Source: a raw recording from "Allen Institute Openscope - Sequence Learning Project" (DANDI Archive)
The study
Head-fixed mice on a running wheel passively watch three 2 s greyscale natural movie clips (A, B, C) while two-photon calcium imaging covers four visual cortical areas at two depths each. Random-order sessions come before and after training sessions with the fixed order A-B-C. The study asks whether cortical neurons come to predict a learned sequence, and whether this is common to several areas.

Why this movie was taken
It is one of many recordings in the collection, not chosen for what it shows. Awake male mouse 690567 (144 days, Cux2-CreERT2;Camk2a-tTA;Ai93) is 6 min into a training session, repeats 62-72 of 500, with one earlier training session on record. Posteromedial visual cortex (PM), 275 µm deep. GCaMP6f in upper-layer excitatory neurons brightens when a cell fires. Left: fluorescence. Right: same field as dF/F against each pixel's median in this clip, 0 to +50%; flickering speckle is noise. 142 frames over 59.32 s (about 0.42 s apart, 4 raw frames averaged), smoothed, motion-corrected by the authors; 1.2 µm pixels. Clips run back to back, A starting at 0.8 s and every 6 s after. Mean running speed is 46-68 cm/s until about 51 s, 31 at 51-54 s, then 0.

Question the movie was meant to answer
Which cells in this field change brightness, when, and is there any relation to the clips or running?

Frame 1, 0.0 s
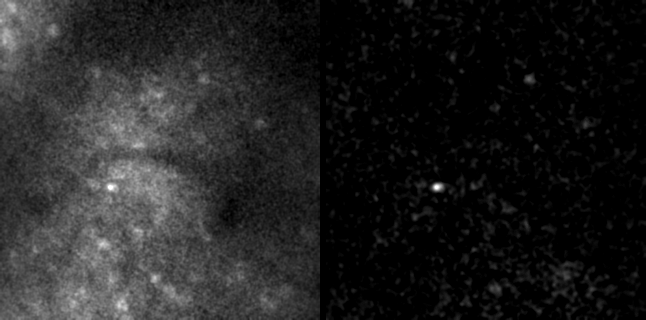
The field holds layer 2/3 excitatory neurons of PM, a higher visual area that receives input from V1 and other visual areas, along with signals related to running and arousal. When one of these cells fires, calcium enters through voltage-gated channels and binds GCaMP6f. Fluorescence then rises within tens of milliseconds and decays over several hundred, so a brief burst spans only a frame or two here, while a longer signal implies sustained or repeated firing. The diffuse glow is mostly neuropil, the mixed dendrites and axons around dimly labelled somata; the dark arc and round gap within it are probably blood vessels. With A, B and C repeating every 6 s, a clip-driven cell should return at the same phase each cycle, whereas a running-related cell should change when the mouse slows after 51 s.

At this moment the mouse is running fast and clip C is in its last 0.8 s. One compact source just below the vessel arc, probably a soma, stands well above its own median and is also the brightest point in raw fluorescence. Its firing may have begun before the recording. A few other spots rise only faintly, so activity is sparse, and one frame cannot link that cell to clip C or to running.

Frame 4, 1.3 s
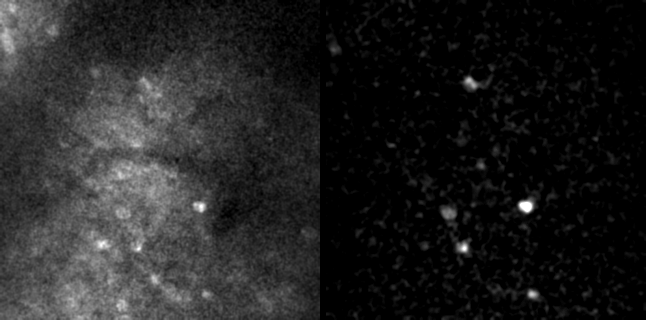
A different small set of PM neurons has become active about half a second after clip A began, while the source below the vessel arc has gone quiet. That source stayed bright at 0.4 s, dimmed by 0.8 s and was gone by 1.3 s. This fits firing that ended near the C-to-A boundary, followed by calcium clearance and GCaMP6f decay. It is smaller than the soma now visible nearby as a ring, the shape expected when the indicator is kept out of the nucleus, so it may be a dendrite or the edge of a cell rather than a whole soma.

The strongest new response is in a cell beside the round dark gap, which went from near baseline to bright within one frame, suggesting a burst. The ring-shaped soma and at least three other sources rose more weakly. Their timing suits a visual response to A, but spontaneous firing is possible until later cycles show repeats. Mean running speed stayed high, so nothing here separates running from clip effects.

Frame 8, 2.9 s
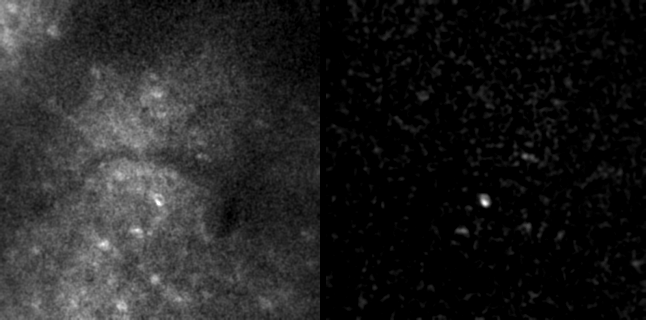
PM activity passes from one small group of neurons to another through clip A, with few cells active at once. The cell beside the round gap faded over about a second after its burst, as expected if firing stopped and calcium was cleared while GCaMP6f released it. The ring-shaped soma was already near baseline at 1.7 s. A cell just above the gap became active at 1.7 s, stayed up at 2.1 s and then faded. Another, below the arc, peaked at 2.5 s and has now largely dimmed.

The brightest cell now is a different ring-shaped soma below the arc. Clip B began only 0.1 s ago, and this cell had already risen faintly at 2.5 s, so its firing probably started late in A, though B may have added to it. Such staggered activity could reflect tuning to successive movie features, anticipation of B, or spontaneous firing. One cycle cannot separate these, and fast running continues throughout.

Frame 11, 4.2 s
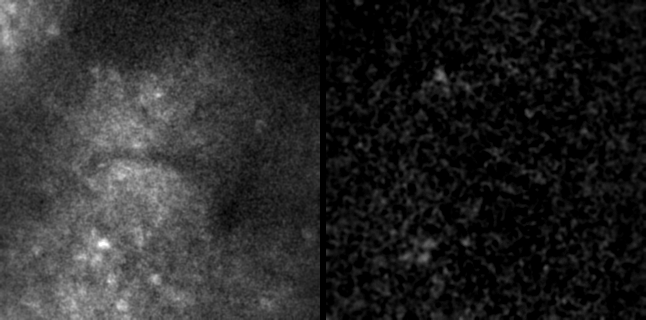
Firing in PM keeps moving between small groups of neurons during clip B, with no sign of a broad population response. The faint lift over the whole field from 3.4 s is as large inside the dark vessel gap as in the brightest tissue, so it is probably stray screen light rather than neuropil activity. The ring-shaped soma below the arc fell sharply by 3.4 s and reached baseline by 3.8 s, so its burst was brief and B did not sustain it.

Two other cells then took over in turn. A bright soma farther below the arc rose at 3.4 s and had mostly faded by 3.8 s, and an isolated ring-shaped soma on the far side of the field, faint at 3.4 s, peaked at 3.8 s and is now almost back to rest. The first stays bright in raw fluorescence even near its own median, which probably reflects high indicator expression or a high resting level rather than continuous firing.

By 4.2 s only weak signals remain, in a cluster around that bright soma and in one source above the arc. Input from successive features of B could produce this order, but so could spontaneous firing; the next B, at 8.8 s, offers the first test.

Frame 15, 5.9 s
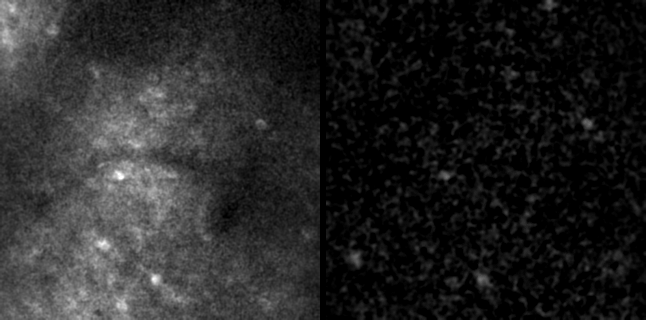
A soma tucked under the arc and the isolated soma fire as B gives way to C, so firing continues to pass between single cells across the clip boundary. The soma under the arc (the arc soma) flares at 4.6 s, falls to about half at 5.0 s, recovers at 5.5 s and is fading now. Two bursts best explain this, the second arriving before the calcium from the first had cleared. It lies about 13 µm from the compact source seen at 0.0 s and is roughly twice its size or more, and that source stays dark here, so these are two different structures.

The isolated ring-shaped soma across the field, apparently the one that peaked during B, rises at 5.0 s, peaks at 5.5 s and is fading, so it is not selective for B alone. Two weaker sources far below the arc are now rising.

The arc soma's first burst began just before C and its second just after, so it could follow late B, early C or neither. The compact source, strong at 0.0 s in late C, has not returned at nearly the same phase now, so nothing yet shows clip locking.

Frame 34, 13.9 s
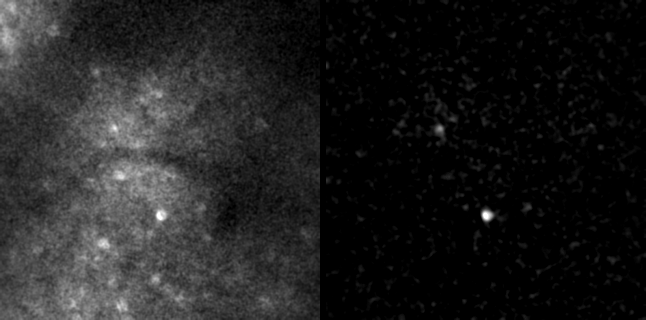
Several PM cells now recur at the same points in the sequence, the first real hint of clip locking, although activity is still sparse. The ring-shaped soma that fired at the first B onset is active again from 8.0 to 9.3 s. It rises before B starts at 8.8 s, so a late feature of A, or expectation of B, could drive it as well as B itself. The cell beside the round gap fires weakly at 7.2 and 13.0 s, early in A as at 1.3 s. A soma above the arc is strong at 8.0 s and rising again now, both just over 1 s into A. The high-baseline soma rises at 9.3 s, matching its 3.4 s response to B.

The arc soma is strong at 6.3 to 6.7 s, at the end of C, and flares again from 10.5 to 11.4 s, spanning the B-to-C switch as before. Other cells do not repeat: a different soma above the arc flares at 8.4 s, and the brightest cell now, a soma below the arc, was silent at 8.0 s, nearly the same phase of A.

These repeats probably reflect visual drive by particular movie features, but two or three cycles could agree by chance. Running stays fast, and repeats in a fixed order cannot separate sensory drive from learned prediction.

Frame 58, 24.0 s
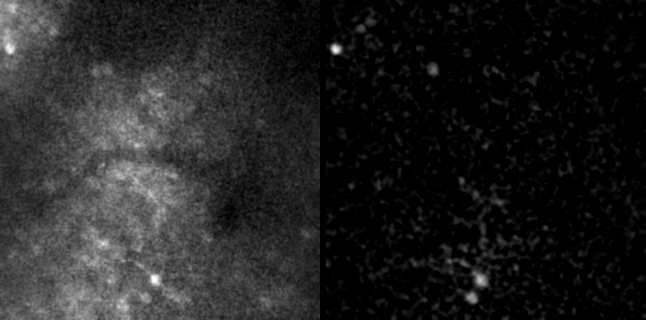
The isolated soma gives its strongest response so far, and PM's clip locking becomes clearer. That soma reaches about twice its resting brightness at 15.6 to 16.0 s, 0.8 to 1.2 s into B, and brightens again at 17.2 s, early in C, repeating the B-then-C pair of 3.8 and 5.5 s. It is active once more from 20.2 to 21.5 s, across the A-to-B switch. The ring-shaped soma below the arc fires at 14.7 to 15.1 and 20.6 to 21.5 s, so it has now fired around all four B onsets. The cell beside the round gap is strong at 19.4 s, 0.6 s into A, close to its earlier times. Recurring movie features probably drive these cells, though learned timing remains possible.

The arc soma is less consistent. It fires just after C begins at 17.2 s, then through late A at 19.8 to 21.0 s, and misses the C onset at 22.8 s.

At 24.0 s a soma far below the arc is bright, with thin processes beside it and fainter branches toward the arc. It was also active near this point of C at 5.9 s. Calcium entering dendrites during a burst could explain the processes, but the farther branches may belong to another neuron. Fast running continues, so running-related activity remains untested.

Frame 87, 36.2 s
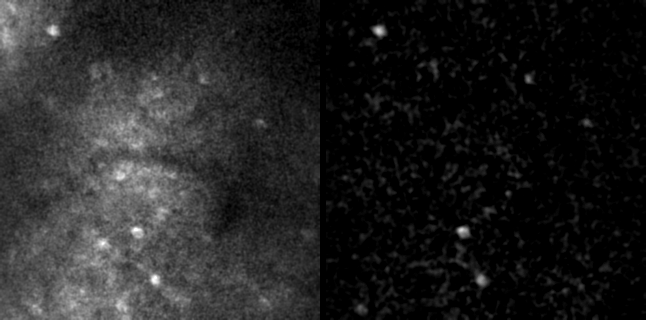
PM's clip-linked cells return in both cycles of this stretch, but not every time. The isolated soma is bright at 27.8 and 33.7 s, each about 1 s into B, and again at 35.3 s in C, so B features drive it and a C feature sometimes does too. A soma below the arc fires at 28.2 and 34.1 to 34.5 s, both about 1.4 s or more into B. The ring-shaped soma fires around both B onsets, though about half a second late at 27.3 s. The cell beside the round gap, in contrast, barely responds early in A and fires in B at 27.3 to 27.8 s.

Late C engages the soma far below the arc again now, 1.4 s into the clip, as at 24.0 s. It was near baseline at 30.3 s, also late in C, when another soma below it flared strongly, so its response is unreliable from cycle to cycle.

The arc soma is active from 34.5 to 35.8 s, across the B-to-C switch, but it missed the switch at 28.8 s and fired at 32.0 s, during A. A soma near the upper edge stays bright from 35.3 s to now, suggesting repeated firing.

Few cells are active at once, and almost none at 31.1 s despite fast running, so running alone does not keep these cells firing.

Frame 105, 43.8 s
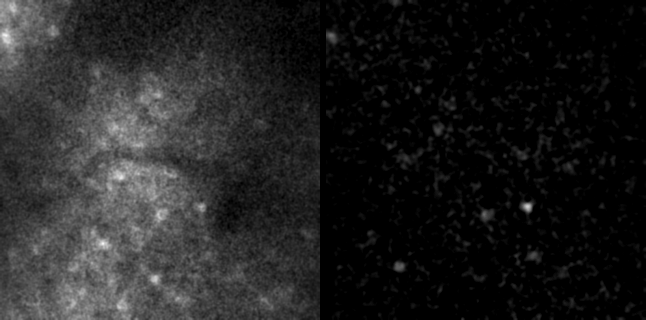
Most of PM's clip-linked cells fire in order in this cycle, each close to its earlier phase. A soma above the arc fires at 37.9 to 38.3 s, just over 1 s into A as at 8.0 and 13.9 s. The ring-shaped soma peaks at 39.1 s, having risen just before B begins. The isolated soma is bright at 39.5 to 40.0 s, about 1 s into B, and the late-B soma below the arc is strong at 40.4 s. The soma far below the arc rises at 42.1 s, 1.3 s into C, as at 24.0 and 36.2 s. A chain of cells tuned to successive movie features would produce this.

The arc soma is bright from 40.4 to 42.1 s and fading by 42.5 s, again across the B-to-C switch, despite its earlier misses and its firing during A. Another soma below the arc, active at 36.2 to 36.6 s late in C, fires again from 38.7 to 40.0 s. It was also active in late A at 2.5, 14.7, 20.6 and 32.8 s, so it probably prefers features in both clips.

The cell beside the round gap rises only weakly at 37.0 s, 0.2 s into A, but strongly at 43.3 s, 0.5 s into A, and is fading now. Its timing is steady while its size varies, as reported for movie responses of V1 neurons across weeks [PMC8397750]. Running remains fast, which cannot explain this turnover.

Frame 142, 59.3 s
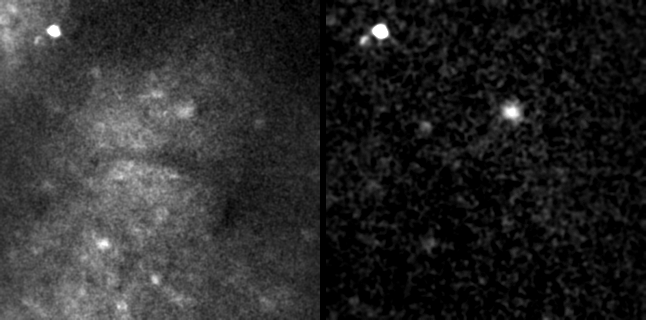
As the mouse slows and stops, PM shifts from brief clip-timed bursts to longer activity in a few cells. While it still runs, the ring-shaped soma fires at 45.0 s and weakly from 50.5 to 51.3 s, the cell beside the round gap at 49.2 s, early in A, and the isolated soma at 51.7 s, 0.9 s into B. In the cycle from 54.8 s, with the mouse still, all of these cells and the late-B soma stay silent at their usual phases. That fits clip responses that weaken with arousal, although one stop cannot show it.

Three neurons fire strongly around the stop. The high-baseline soma lights up from 52.6 s and at 53.0 s shows at least three dendrites, some reaching about 100 µm, as expected if a strong burst carries calcium into them. It dips near 55.5 s, then peaks again at 56.0 to 56.8 s. A soma near the upper edge is bright from 53.4 s to 57.6 s, dims by 58.5 s and flares again at 58.9 s; it too shows processes at 53.4 and 58.9 s. The soma far below the arc rises at 53.8 s, about 1 s into C and close to its usual phase, but stays up until 56.4 s. Its processes and the branches toward the arc reappear with it, so those branches more probably belong to it.

A soma above the arc, rising since 57.6 s, is now strong. The tissue pattern hardly changes across the stop, so a large focus shift is unlikely to explain these changes. Repeated firing is more plausible.

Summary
In PM, layer 2/3 neurons fire sparsely, and the active group changes every second or so. Calcium entering during firing lights GCaMP6f, which fades once firing stops. During fast running most signals lasted one to three frames, and many came back at the same point of the 6 s sequence.

The most reliable cell is a ring-shaped soma below the vessel arc. It fired around nine of ten B onsets (strongest at 2.9, 21.0, 39.1 and 45.0 s), often rising just before B began. The cell beside the round gap fired early in A (1.3, 19.4, 43.3, 49.2 s), with steady timing but variable size. The isolated soma fired about 1 s into B (3.8, 16.0, 27.8, 33.7, 40.0, 51.7 s), sometimes again in C. A soma below the arc fired late in B (28.2, 34.5, 40.4 s), and the soma far below the arc late in C (5.9, 24.0, 36.2, 42.1, 53.8 s). All but the first missed several cycles.

As the mouse slowed and stopped, these clip-timed bursts largely disappeared, while a few cells stayed active for seconds. The high-baseline soma was active from 52.6 s, with peaks at 53.0 and 56.4 s. The soma near the upper edge was bright from 53.4 to 57.6 s and again from 58.9 s. A soma above the arc was rising from 57.6 s.

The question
The movie answers most of it. It shows which cells brighten and when: small, changing groups. A relation to the clips is clear for some cells while the mouse runs: about half of the 62 most active sources repeat their timing across cycles more than chance allows, against 4 of 62 control spots without cells. Much of the faint, field-wide brightening in B is not neural. It is equally large in a vessel and in bright tissue, and in another recording of this field, with the clips in random order, it follows clip B and stays flat on grey screen, so it is probably stray screen light.

A relation to running is suggested but not settled. In running cycles about a quarter to two-thirds of clip-linked cells fired at their expected phase; in the one stationary cycle 1 of 15 did. Fast running alone did not keep cells firing (31.1 s). Fixed order cannot separate sensory drive from learned prediction.

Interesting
1. Running may make PM's clip responses more reliable rather than larger overall. After the stop, clip timing was lost although a few cells fired longer. In the next day's recording of the same field, with the mouse mostly still, only 6 of 62 sources repeated their timing, near chance, although firing was about as common. In other work, PM activity often falls as running speed rises, yet visual responses across cortical areas are decoded better during running [PMC8967903]. Confidence is moderate: there is one stop, and the days differ. Test: many starts and stops in one session, with pupil tracking.

2. The ring-shaped soma often rises before B starts, clearly at 8.0 to 8.4 s. It may respond to the end of A, or anticipate B. That it recurs is clear; its cause is not. Test: present A followed by other clips or grey in random order, with the mouse running.

3. Strong firing lit dendrites in three neurons: the soma far below the arc (24.0, 54.3 s), the high-baseline soma (53.0 s, some branches about 100 µm long) and the upper-edge soma (53.4, 58.9 s). Most cases cluster around the stop, so a state change may favour strong bursts that invade dendrites. Confidence is moderate. Test: sparse labelling and faster imaging across depths.

